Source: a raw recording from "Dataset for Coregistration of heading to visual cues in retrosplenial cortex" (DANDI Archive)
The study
Awake mice are head-fixed under a two-photon microscope inside an air-floated circular chamber with visual cues on its wall. A motor turns the chamber and the mouse walks along with the floor, so its heading relative to the cues changed while its head stayed still. The authors ask how retrosplenial cortex aligns the sense of heading with visual landmarks.

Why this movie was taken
It is one of many recordings, not chosen for what it shows, so it may be uneventful. Female mouse SKKS090 (TITL-GCaMP6s, Slc17a7-Cre) expresses the calcium indicator GCaMP6s in excitatory neurons; cell bodies and neuropil in retrosplenial cortex are imaged through a cranial window. One grey panel: brighter means more calcium, as when a neuron fires. The clip has 180 frames, 0.3 s apart (0 to 53.7 s), each an average of 3 raw frames, from part of a longer recording. Pixels are 2.18 µm (field about 830 µm); light smoothing, fixed contrast, no motion or bleaching correction; the view may be rotated or mirrored. The chamber is still from 0 to 3.8 s, then turns at about 20 degrees/s from 3.9 s to the end; the starting heading (-139 degrees) recurs at 22.4 and 40.8 s. Lighting during the clip is not recorded.

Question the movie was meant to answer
Does the fluorescence of retrosplenial neurons vary with chamber movement or the mouse's heading relative to the cues, and if so in which cells and when?

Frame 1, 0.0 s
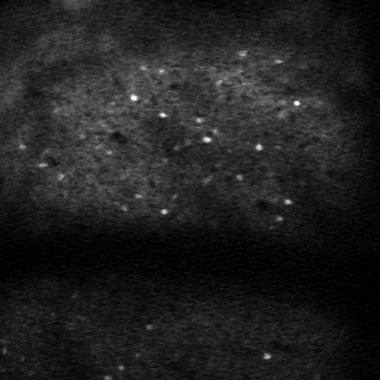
The retrosplenial cortex lies along the midline and receives both head-direction signals, largely by way of the anterior thalamus, and visual input, so its excitatory neurons are well placed to tie the sense of heading to landmarks. In other recordings, some of these neurons fire over a limited range of headings, while others follow turning or visual cues. Here the excitatory neurons carry GCaMP6s, which brightens when spikes let calcium into the cell and fades over a second or so, so each signal trails and smooths the firing. The experiment is about to rotate the chamber around the mouse, which tests whether cells respond to motion itself or return to activity each time the same heading comes round.

For now the chamber is still at -139 degrees. About two dozen cell bodies, roughly 10 to 15 µm across, stand out from a dim felt of dendrites and axons, while most neurons blend into it, as expected of sparse firing. Small dark gaps are probably blood vessels, and the broad dark band is probably the midline sinus shading the tissue between the two hemispheres. A single frame cannot separate cells that are firing now from cells with high resting calcium or strong indicator expression.

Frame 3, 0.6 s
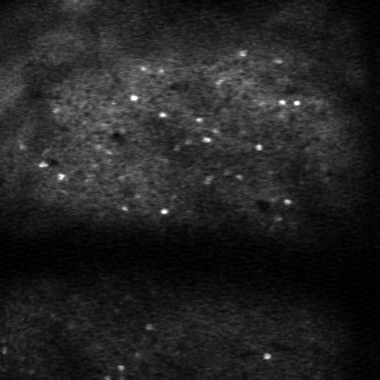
A few retrosplenial neurons load with calcium while the chamber is still, so this firing cannot be driven by rotation. The clearest is a cell beside the steadily bright neuron on the far side of the field from the large dark vessel gaps: it is faint through 0.3 s, then matches its neighbour by 0.6 s. A rise within one 0.3 s step suits a short burst of spikes, and because the neighbour some 30 µm away hardly changes, a shift of the focal plane is an unlikely cause. A cell near the opposite edge of the same hemisphere brightens by 0.3 s and stays bright, and another close to the midline brightens more modestly.

Several dimmer cells fade, but the vessel outlines also change slightly, so small tissue movement could explain those. The active cells may prefer this heading, or may follow posture, stepping or ongoing cortical activity; the return to -139 degrees at 22.4 s offers a first test. The surrounding neuropil shows no coordinated surge.

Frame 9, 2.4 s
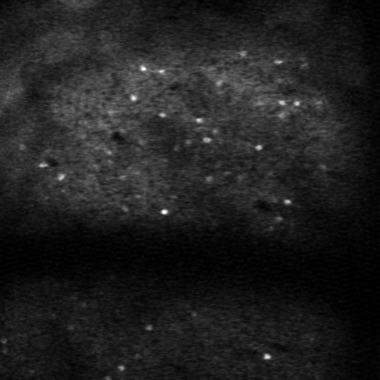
Activity passes between individual retrosplenial neurons while the chamber stays still, so the set of active cells changes even at a fixed heading. Along the border of the labelled tissue farthest from the midline, one neuron jumps in brightness between 1.2 and 1.5 s and remains bright, as a burst would leave it given GCaMP6s's slow decay. A neighbour about 40 µm away brightens later, by 2.1 s. The lag argues against one focal shift raising both, but does not show that the first cell drives the second; shared input is just as possible.

Meanwhile, the bright neuron about 70 µm away, toward the midline, dims over the interval, as do several others, including the pair noted at 0.6 s. Probably their firing has slowed and calcium is being cleared. A bright cell beside the midline changes little, so the dimming is not uniform. With heading constant, these shifts probably reflect behaviour or ongoing cortical activity, giving a baseline against which rotation responses must stand out.

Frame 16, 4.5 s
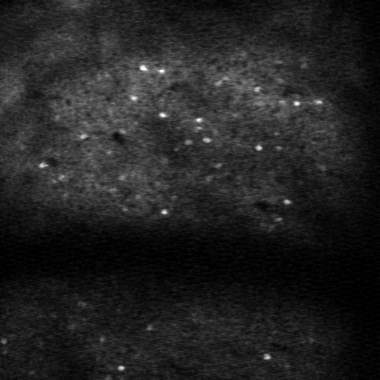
As the chamber starts to turn, rotation onset recruits a scattered subset of retrosplenial neurons. About 19 cells brighten between 3.9 and 4.5 s, against at most nine in any equal step while the chamber was still. The outermost neuron in the row of three where the 0.6 s pair lies doubles by 4.2 s and is brightest by 4.5 s. A neuron some 75 µm from the central vessel gap, until now faint, also doubles at 4.5 s, as do one on the far side of the tissue and a fainter one across the midline. The response is not uniform: the middle neuron of the row holds steady, and the third fades.

Heading has moved only about 12 degrees, so cue motion, stepping or arousal explains these rises at least as well as heading. Vestibular drive, which dominates turning signals in mouse retrosplenial cortex [PMC8823706], is missing because the head stays still. Two central neurons began brightening before the turn, so ongoing activity contributes. Small tissue movement at 4.5 s could account for some of the sudden appearances, but probably not for most of them.

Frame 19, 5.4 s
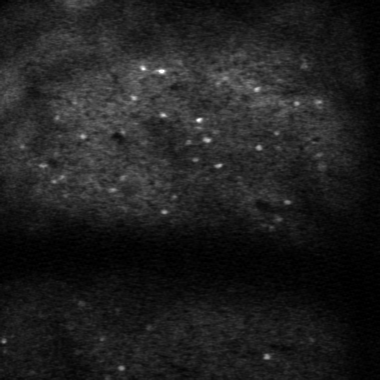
Single retrosplenial neurons gain activity as the chamber swings through about its first 30 degrees, while many cells that were bright before the turn lose calcium. A central neuron on the midline side of the central group is faint at 4.2 s, stronger by 4.8 s and bright at 5.1 and 5.4 s. This stepwise build-up suits repeated spikes outpacing GCaMP6s decay. A neighbour about 50 µm away emerges more weakly from 4.8 s.

In the row of three, the middle neuron dims by 4.8 s, and the outermost one, which rose at rotation onset, holds until about 5.1 s and then falls partway back. In the pair at the outer border, one cell dims by 5.4 s while the other stays bright. The neuron near the central vessel gap that rose at onset keeps most of its gain. Some of the widespread fading could reflect a small focus shift, but not the simultaneous rises; falling firing in cells engaged during the still period is the simpler reading.

The central neuron may prefer this heading or a cue now in view, or may follow stepping or arousal. Heading tuning predicts that it brightens again near 23.5 s.

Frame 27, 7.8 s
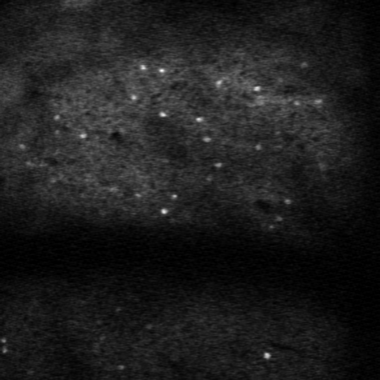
Excitatory retrosplenial neurons peak one after another as the chamber turns from about 30 to 75 degrees past its starting heading, while others decline. A cell beside the midline, modest at 5.7 s, is bright by 6.3 s, strongest around 6.6 s and fading by 7.8 s. A neuron on the far side of the tissue also rises by 6.3 s, and a central one strengthens from about 6.0 s. Later still, a cell about 80 µm from that far-side neuron emerges from the neuropil at 6.9 s and is distinct by 7.5 s.

Meanwhile, a bright central neuron loses about a third of its signal between 5.7 and 7.2 s, plausibly as firing slows and calcium is cleared. The central neuron that built up at 5.1 s instead stays near that level through 7.8 s, so it has kept firing across some 50 degrees, which fits broad tuning or a behavioural state better than narrow tuning. Across the midline, a second cell appears beside a steadier one from 6.9 s.

Such staggered timing fits cells tuned to different headings or cues, but the turnover seen before rotation looked similar. Heading tuning predicts that the midline cell peaks again near 25 s and the late far-side cell near 26 s.

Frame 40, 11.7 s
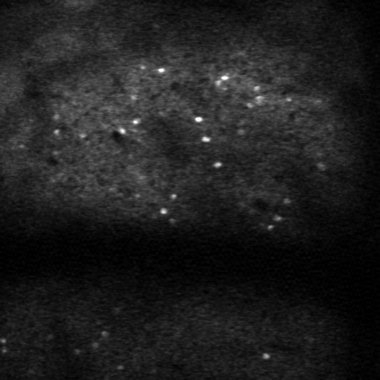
Retrosplenial neurons keep taking turns as the chamber swings from about 80 to 155 degrees past its starting heading, and much of the ensemble active before rotation has now gone quiet. Of 49 cells clearly bright while the chamber was still, 26 have fallen below half. The fine structure of the neuropil stays largely the same, so reduced firing explains most of this better than loss of focus.

The cell on the rim of the central vessel gap emerges from 8.4 s, weakens at 9.6-10.5 s, then returns, in step with the vessel's outline and opposite to one of two nearly touching neurons toward the outer border. Focus shifts probably contribute there.

Other changes are better evidence of activity. A neuron about 35 µm from that rim cell emerges at 8.1-8.4 s and persists through both focal states, though it dips at 11.1 s. A central neuron brightens sharply between 11.1 and 11.7 s while the vessel barely changes, as a burst would produce. Another central cell nearly halves at 9.0 s and is faint by 11 s, plausibly as calcium clears. If heading drives the late burst, it should recur near 30 s.

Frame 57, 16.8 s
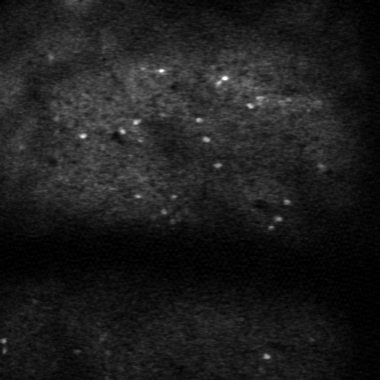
Retrosplenial neurons hand activity on again as the chamber swings from about 155 to 250 degrees past its starting heading. The clearest recruit lies about 85 µm from the rim cell, across the central vessel gap. It is the neuron that brightened as rotation began; after fading to about half by 13 s, it climbs from 14.4 s, is strongest near 15.9 s and still bright at 16.8 s, as renewed spiking would produce. A neuron in the outer group about doubles over the same 15.0-15.9 s, so the two may share a drive.

Other cells decline on their own schedules. A bright neuron beside the midline fades from about 13 s; of the central cells, one dims gradually from 11.7 s, while its neighbour about 45 µm away peaks near 14.4 s before falling. These separate time courses suggest firing that slows cell by cell.

At 15.9 s, however, the two nearly touching outer neurons briefly swap brightness while several other cells brighten and the rim cell dims, so a focus shift probably contributes. The recruit's rise starts earlier and outlasts that swap, making activity more likely. If it follows heading, it should return near 34 s; behaviour or arousal need not repeat on that schedule.

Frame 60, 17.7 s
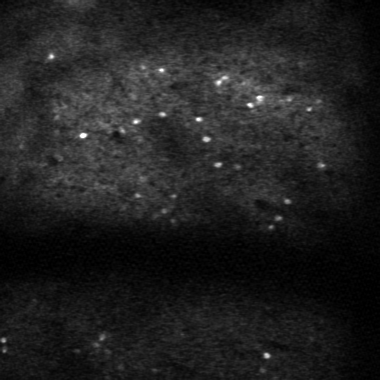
Retrosplenial neurons brighten together as the chamber swings from about 250 to 270 degrees past its starting heading: some 15 cells gain between 17.1 and 17.7 s, the widest joint rise since rotation began. A clear case of renewed firing is a central cell about 95 µm from the rim cell, which had been bright until 8.7 s and then faint: it is barely visible until 17.1 s, distinct at 17.4 s and bright at 17.7 s, a build-up expected from repeated spikes. A neuron far out toward the edge of the tissue jumps at 17.4 s and stays bright, while the recruit across the vessel gap strengthens further.

Other central cells, two in the outer group and a few across the midline also gain, so a shared drive such as arousal or stepping is plausible; heading tuning alone would not be expected to recruit so many at once. The rim cell dims again and the two nearly touching outer neurons reverse their relative brightness, so a focus shift adds to some of these changes, but it does not readily account for most of the rises. Heading tuning predicts that the first two cells return near 36 s.

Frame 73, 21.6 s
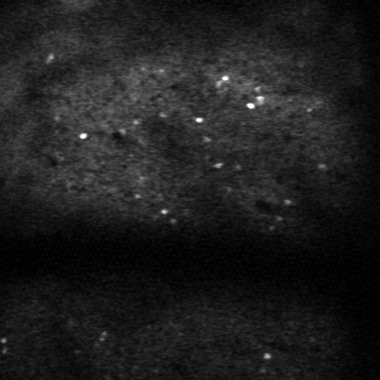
A midline-side retrosplenial neuron fires again as the chamber swings from about 270 to 345 degrees past its starting heading, while several earlier participants fall back. This is the cell beside the midline that peaked near 6.6 s and faded after 13 s: dim at 18.0 s, it more than doubles between 18.3 and 18.6 s and is still distinct at 21.6 s. A focus shift at 18.9 s, seen as the two nearly touching outer neurons swapping brightness, cannot explain it, because the cell stays bright once those neighbours swap back. Its two peaks fall some 230 degrees apart, so narrow heading tuning explains it poorly.

Two neurons in the outer group also reach very high brightness by 18.6-18.9 s and stay high, extending the joint rise that began at 17.4 s. The central cell 95 µm from the rim cell largely fades by 19.8 s, so its response was brief, and another central neuron dims gradually, plausibly as calcium is cleared. The recruit across the vessel gap stays at the top of the brightness range, spanning well over 100 degrees since its rise; broad tuning or a behavioural state would fit better than narrow heading tuning.

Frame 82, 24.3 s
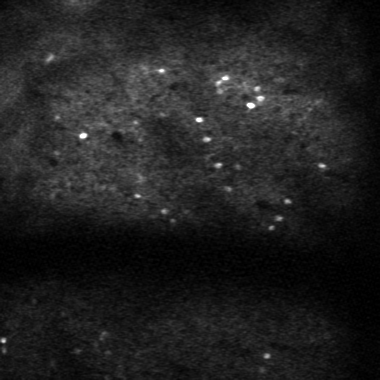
The retrosplenial population completes one full turn, and no shared surge marks the return to -139 degrees at 22.4 s. Instead, a few cells become active in turn. One member of the outer-border pair rises by 22.5 s and is bright at 22.8 s. That pair was also active at this heading before rotation, a match worth checking at 40.8 s, although its sensitivity to focus weakens the case. Of two cells near the midline about 25 µm apart, one strengthens by 23.4 s and the other by 24.0 s. A central neuron, faint through 23.4 s, emerges at 24.0 s and is bright at 24.3 s, probably from a fresh burst. The central neuron that built up at 5.1 s has stayed bright throughout, so it shows no separate peak near the predicted 23.5 s.

The midline-side cell that fired at 18.6 s dims, plausibly as calcium clears, and the rim cell has faded gradually since about 20 s. Many cells gain together at 24.3 s as the outer neurons shift, so refocusing probably inflates that last step. The recruit across the vessel gap stays bright, now for about half a turn, further weakening narrow heading tuning.

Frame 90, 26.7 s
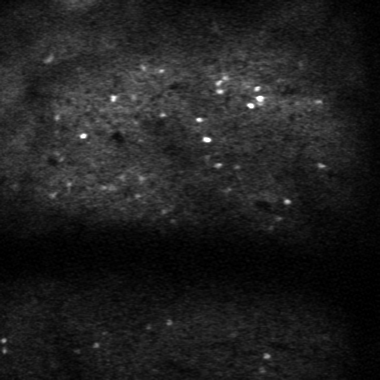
Retrosplenial neurons keep trading activity as the chamber swings from about 35 to 85 degrees past its starting heading on the second turn. The cleanest burst is in a cell toward the outer border, dark until now: it appears at 26.1 s, is bright by 26.4 s and peaks at 26.7 s, while nearby cells change little, as spiking in one neuron would produce.

A central neuron, already modestly bright, climbs further by 25.2-25.5 s and stays bright to 26.7 s. It rises during a focus shift but outlasts it, so continued firing is likely. It was dimming at this heading one turn earlier, and the midline cell predicted to peak near 25 s stays dim, so neither supports heading tuning.

One far-side neuron does brighten again at 25 s, a turn after its 6.3 s peak. However, it also rose near 8.7 and 18.6 s, at other headings, each time as fine tissue structure shifted, so refocusing may drive the match. Several cells beside the midline fade, plausibly as calcium clears.

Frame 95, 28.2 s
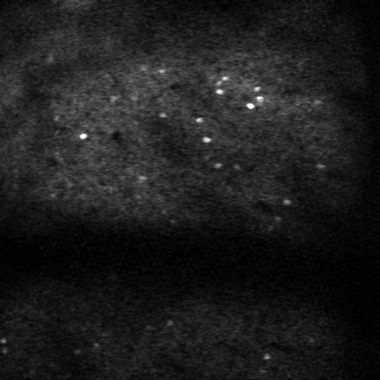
Excitatory retrosplenial neurons mostly wind down as the chamber swings from about 85 to 115 degrees past its starting heading on the second turn; no cell strongly joins the active set. The cell toward the outer border that peaked at 26.7 s falls smoothly, to under two thirds by 27.3 s and about 40% by 28.2 s. It halves in roughly 1 s, and its fall begins before the two nearly touching outer neurons swap brightness at 27.6 s, so calcium clearance after a brief burst explains it well: GCaMP6s signals elsewhere in mouse cortex halve in about 0.4-1.8 s on average [PMC4177405].

Two central neurons about 45 µm apart dim more gradually, fitting slower firing. Cells across the midline also fade by 28.2 s, which could reflect lower shared drive or a focus shift. The recruit across the vessel gap stays bright, now for about three quarters of a turn since its second rise, so sustained activity or high resting calcium explains it better than heading tuning.

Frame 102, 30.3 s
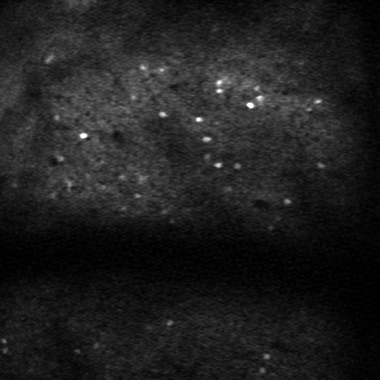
Central retrosplenial neurons fire again, one after the other, as the chamber swings from about 115 to 155 degrees past its starting heading on the second turn. One brightens at 28.8 s and then dims; its neighbour about 45 µm away, modest through 28.8 s, is bright by 29.1-29.4 s and ends the interval about as bright after a small dip. Opposite trends in two close cells favour separate firing over a focus shift.

The central burst at 11.7 s predicted a recurrence near 30 s. That burst belonged to the first of these neurons, which is now dimming, while the later one showed no burst at 11.7 s, so the heading prediction fails.

By 30.3 s several other central and outer cells brighten together, one at the tissue edge rising from 29.7 s; it is the outermost neuron of the row of three that responded at rotation onset. Shared drive such as stepping or arousal could produce this, but the two nearly touching outer neurons also swap brightness, so refocusing probably inflates the gain. The recruit across the vessel gap remains bright.

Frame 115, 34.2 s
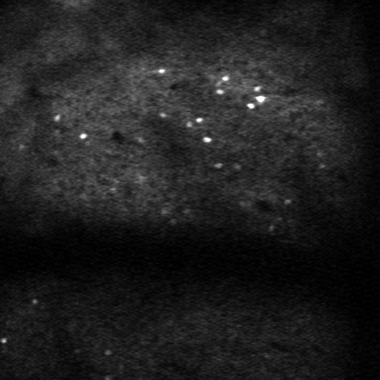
Retrosplenial neurons recruit a new subset as the chamber swings from about 155 to 230 degrees past its starting heading on the second turn. A central neuron about 25 µm from a brighter neighbour is dark until 32.4 s, emerges from 32.7-33.0 s and peaks near 33.9 s. It was silent one turn earlier, so this is probably new spiking rather than heading tuning. In the outer group of three, one neuron strengthens from 31.5 s and another stays bright. The third doubles between 32.4 and 33.0 s, but it has brightened with most earlier focus shifts, and fine tissue structure begins to shift now, so refocusing probably contributes.

The outer-border pair trades brightness: one cell is bright by 33.0 s and its partner nearly gone by 34.2 s, when the two nearly touching neurons also swap. A cell toward the tissue edge rises at 33.6-34.2 s with the same shift. The central neuron that rose at 29.4 s dims only modestly from 30.9 s and recovers by 33.6 s, so it stays engaged. The recruit across the vessel gap shows no peak near 34 s and dims slightly, so its heading-tuning prediction fails.

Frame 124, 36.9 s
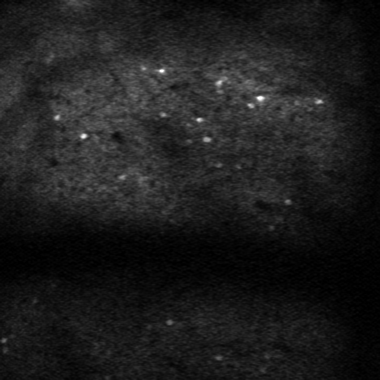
Retrosplenial activity shifts again as the chamber swings from about 230 to 285 degrees past its starting heading on the second turn, but the cells that rise are not those predicted from the first. The neuron at the tissue edge that appears at 34.8 s and is bright by 35.4 s is the outermost of the row of three, which rose at rotation onset; the far-out cell that jumped at 17.4 s stays dim. A midline-side neuron emerges at 35.1-35.4 s and has lost about a third by 36.9 s, as a brief burst would leave it, yet it is not the one that fired at 18.6 s, which also stays dim. A cell across the midline, silent so far, brightens from 35.4 s.

Heading tuning therefore gains no support here. The two nearly touching neurons exchange brightness between 34.2 and 35.4 s, and the missing member of the outer-border pair reappears, so refocusing probably exaggerates the rises. One central neuron dims gradually, plausibly as calcium clears, while the central neuron that peaked near 34 s fades to under half. The recruit across the vessel gap stays bright.

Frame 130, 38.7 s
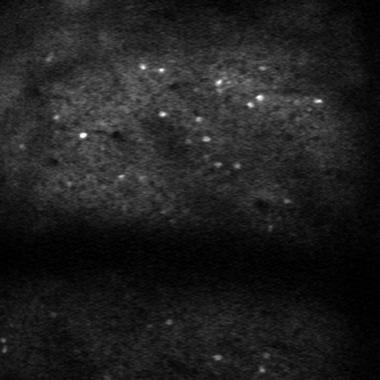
Retrosplenial neurons hand activity to new members as the chamber swings from about 285 to 320 degrees past its starting heading on the second turn. The clearest firing is in a central neuron that is modest through 37.5 s, bright by 38.1 s and still bright at 38.7 s, while a neighbour about 80 µm away dims gradually from 37.2 s, plausibly as calcium clears. Another central neuron nearby holds roughly steady, so opposite changes in firing explain this better than refocusing.

The weaker member of the outer-border pair jumps by 37.8 s and persists, while its partner dims slightly. A cell across the midline brightens at the same step, so a shared drive such as stepping is possible, but the pair's history of swapping leaves a focus shift plausible. No comparable pair rise was noted one turn earlier, near 19.4 s, which gives heading tuning little support.

By 38.7 s a midline-side cell is also distinct, but the two nearly touching neurons shift in relative brightness, so its rise needs confirmation. The recruit across the vessel gap stays bright.

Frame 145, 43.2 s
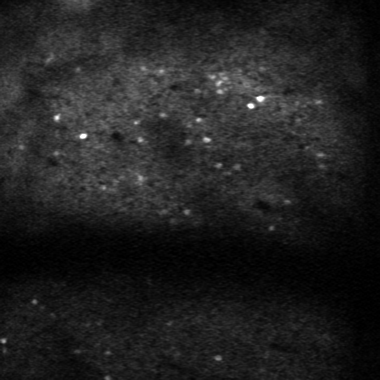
The retrosplenial population again passes the starting heading (40.8 s) without a shared surge, as the chamber swings from about 320 degrees to about 45 degrees into its third turn. The strongest firing comes earlier, in a cell of the outer group about 25 µm from a bright neighbour: it more than doubles between 38.4 and 39.0 s and stays at the top of the brightness range through 43.2 s while other cells fluctuate, as continued spiking would produce. It had already been bright for nearly a full turn from 18 s, so narrow heading tuning does not explain it.

The outer-border pair is already bright before the return. One member dims at 39.6 s, recovers by 40.2 s and fades after 40.8 s, in step with a central neuron. Its activity near this heading therefore recurs only loosely, and refocusing may pace it. A neuron about 45 µm from the rim of the central vessel gap emerges at 40.5 s and persists. The midline-side cell flagged at 38.7 s falls to under half by 39.6 s; calcium clearance could manage that, though tissue movement may speed it.

At 43.2 s several cells appear as the pair dims and the nearly touching neurons both change, so these late gains need confirmation.

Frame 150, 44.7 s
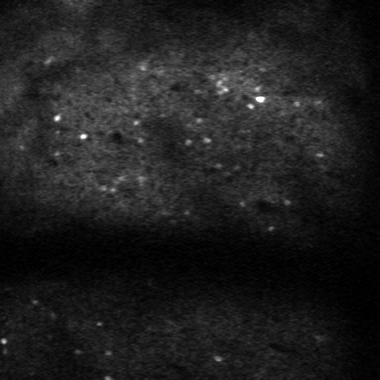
The retrosplenial cortex appears to swap many active cells as the chamber swings from about 45 to 75 degrees past its starting heading on the third turn, but the largest shift in fine tissue structure so far peaks at 43.8-44.1 s and inflates the exchange. One member of the outer-border pair is nearly gone by 43.8 s, as one of the two nearly touching neurons dims. A neuron about 35 µm from the rim of the central vessel gap, silent through 42.9 s, jumps at 43.2 s and is still bright at 44.7 s. A cell across the midline emerges at 43.5 s, and one beside a midline-side vessel gap by 43.8 s; both last, though they arrive with the shift.

The central neuron that jumped near 25 s climbs again, doubling between 42.3 and 43.8 s before dimming, close to the same heading. The far-side neuron of 6.3 and 25 s also brightens at 43.8 s. These are matches for heading tuning, but the earlier 25 s rises also came with a focus shift, so refocusing repeated once per turn could produce both. A central neuron about 40 µm away strengthens at 44.7 s as its neighbour dims, which favours separate firing.

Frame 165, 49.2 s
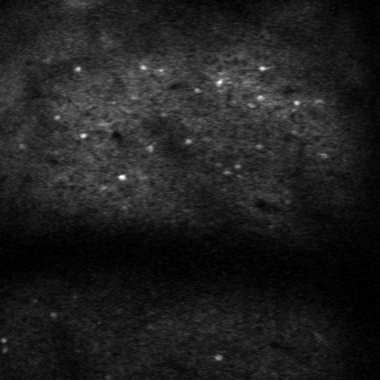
Retrosplenial neurons pass activity to a partly new subset as the chamber swings from about 75 to 165 degrees past its starting heading on the third turn. The clearest recruit is a midline-side neuron, modest at 44.7 s, brighter by 45.6 s, strong by 46.2 s and bright at 49.2 s. It was also active from 35.4 s, at a very different heading, so narrow heading tuning explains it poorly. Its dip at 47.1-47.7 s comes as cells toward the outer border shift, so refocusing probably explains that dip; its rise and persistence suit repeated spiking. A central neuron silent for the whole clip until now rises from 45.6 s and stays bright, and several neurons toward the outer border also emerge and persist.

Meanwhile, the brightest outer neuron dims after 46.8 s, plausibly as firing slows and calcium clears. Of two central neurons about 40 µm apart, one fades steadily while the other peaks near 46.5 and 47.7 s, a contrast that favours separate firing over focus. The latter was nearly silent at 11.7 and 29.4 s, the corresponding headings one and two turns earlier, so its peak is not heading tuning.

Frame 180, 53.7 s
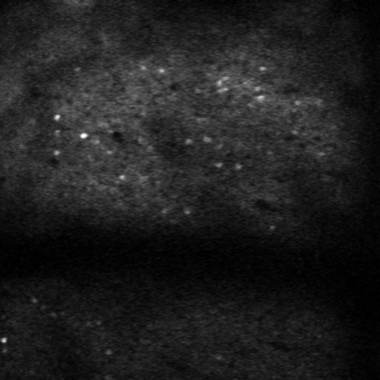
Retrosplenial neurons change partners once more as the chamber swings from about 165 to 255 degrees past its starting heading on the third turn. The best evidence of firing is in the long-lasting recruit across the central vessel gap: it declines steadily to less than half its peak by 51.6 s, doubles by 52.2 s and stays bright through 53.7 s, as renewed spiking would produce. Its brightness therefore reflects changing activity, not just a fixed high resting calcium. One member of the outer-border pair doubles at 49.8 s. A central neuron about 40 µm from a neighbour emerges by 51.6 s and persists. Another central cell and one across the midline fade, plausibly as calcium clears.

At 53.1 s a cell toward the tissue edge brightens sharply, about one turn after it rose near 34 s. It is distinct from the far-out cells of 17.4 and 35.4 s. It also rose near 25 and 43.5 s, at another heading, each time as focus shifted, and the outer group shifts again now, so refocusing is the likelier cause.

Overall, individual cells turn over with occasional joint rises, and this clip does not establish heading or cue tuning.

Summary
Retrosplenial excitatory neurons combine head-direction and visual input, and GCaMP6s reports their spiking as a smoothed, delayed rise in calcium. Activity was sparse and kept changing hands. With the chamber still, single cells already rose at 0.3-0.6 s and 1.2-2.1 s. Rotation onset recruited a subset: about 19 cells rose between 3.9 and 4.5 s, the largest such step in the clip, while others fell. Of 49 cells bright before the turn, 26 were below half by 8-12 s. A second joint rise came at 17.4-18.6 s. Otherwise cells brightened and faded on their own schedules: a midline cell at 6.6 and again 18.6 s, an isolated outer cell at 26.4 s, central neurons at 25 and 29.4 s, an outer cell at 39.0 s, a midline-side cell from 45.6 s. Neither return to -139 degrees (22.4 and 40.8 s) drew a shared surge, and the neuropil stayed broadly steady. One neuron across the central vessel gap rose at 4.5 s and again at 15 s and remained bright until a decline and renewed jump at 52 s. Recurrent focus shifts exaggerated many apparent handovers.

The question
The movie answers partly. Fluorescence varies in individual cells, but also before 3.9 s, so rotation is not required. Movement onset probably engages some cells: most of the step is not readily explained by tissue movement, and a recording from another mouse in this dataset shows a similar one. It could reflect cue motion, stepping or arousal. Heading tuning is not shown. The population pattern grows steadily less similar with time and does not recover after a full turn. Central bursts near 11.7, 29.4 and 47.7 s belong to three different cells, as do the far-out rises near 17.4, 35.4 and 53.1 s. The few cells that do repeat each turn, including rises near 25 and 44 s or 34 and 53 s, mostly follow focus shifts that recur about once per turn. A small tuned minority could be missed; about 12% of retrosplenial units were head-direction cells in freely moving mice [PMC10932540]. Motion-corrected traces over many turns are needed.

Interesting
First, the recruit across the vessel gap stays bright for most of two turns, then falls by more than half and doubles again within 0.6 s. I am fairly confident that it fires persistently rather than merely holding high calcium, but not of the cause; engagement or locomotion are candidates. Its activity could be compared with running speed, pupil size and long still periods.

Second, the ensemble active before the turn largely dissolves: 34 of its 49 cells are below half in the last 12 s. It may drift over tens of seconds, perhaps as the mouse adapts to rotation. Confidence is moderate: some cells began fading before the turn, a second recording from this mouse shows a weaker loss, and slow focal drift could contribute. Repeated start-stop blocks with depth tracking would test this.

Third, neighbours 20-50 µm apart often change independently, and their fast fluctuations are only weakly correlated (about 0.09 on average, against 0.00-0.05 farther apart). This suggests that inputs are mixed locally rather than shared by patches. Confidence is moderate. Longer recordings, after neuropil subtraction and motion correction, would test it.

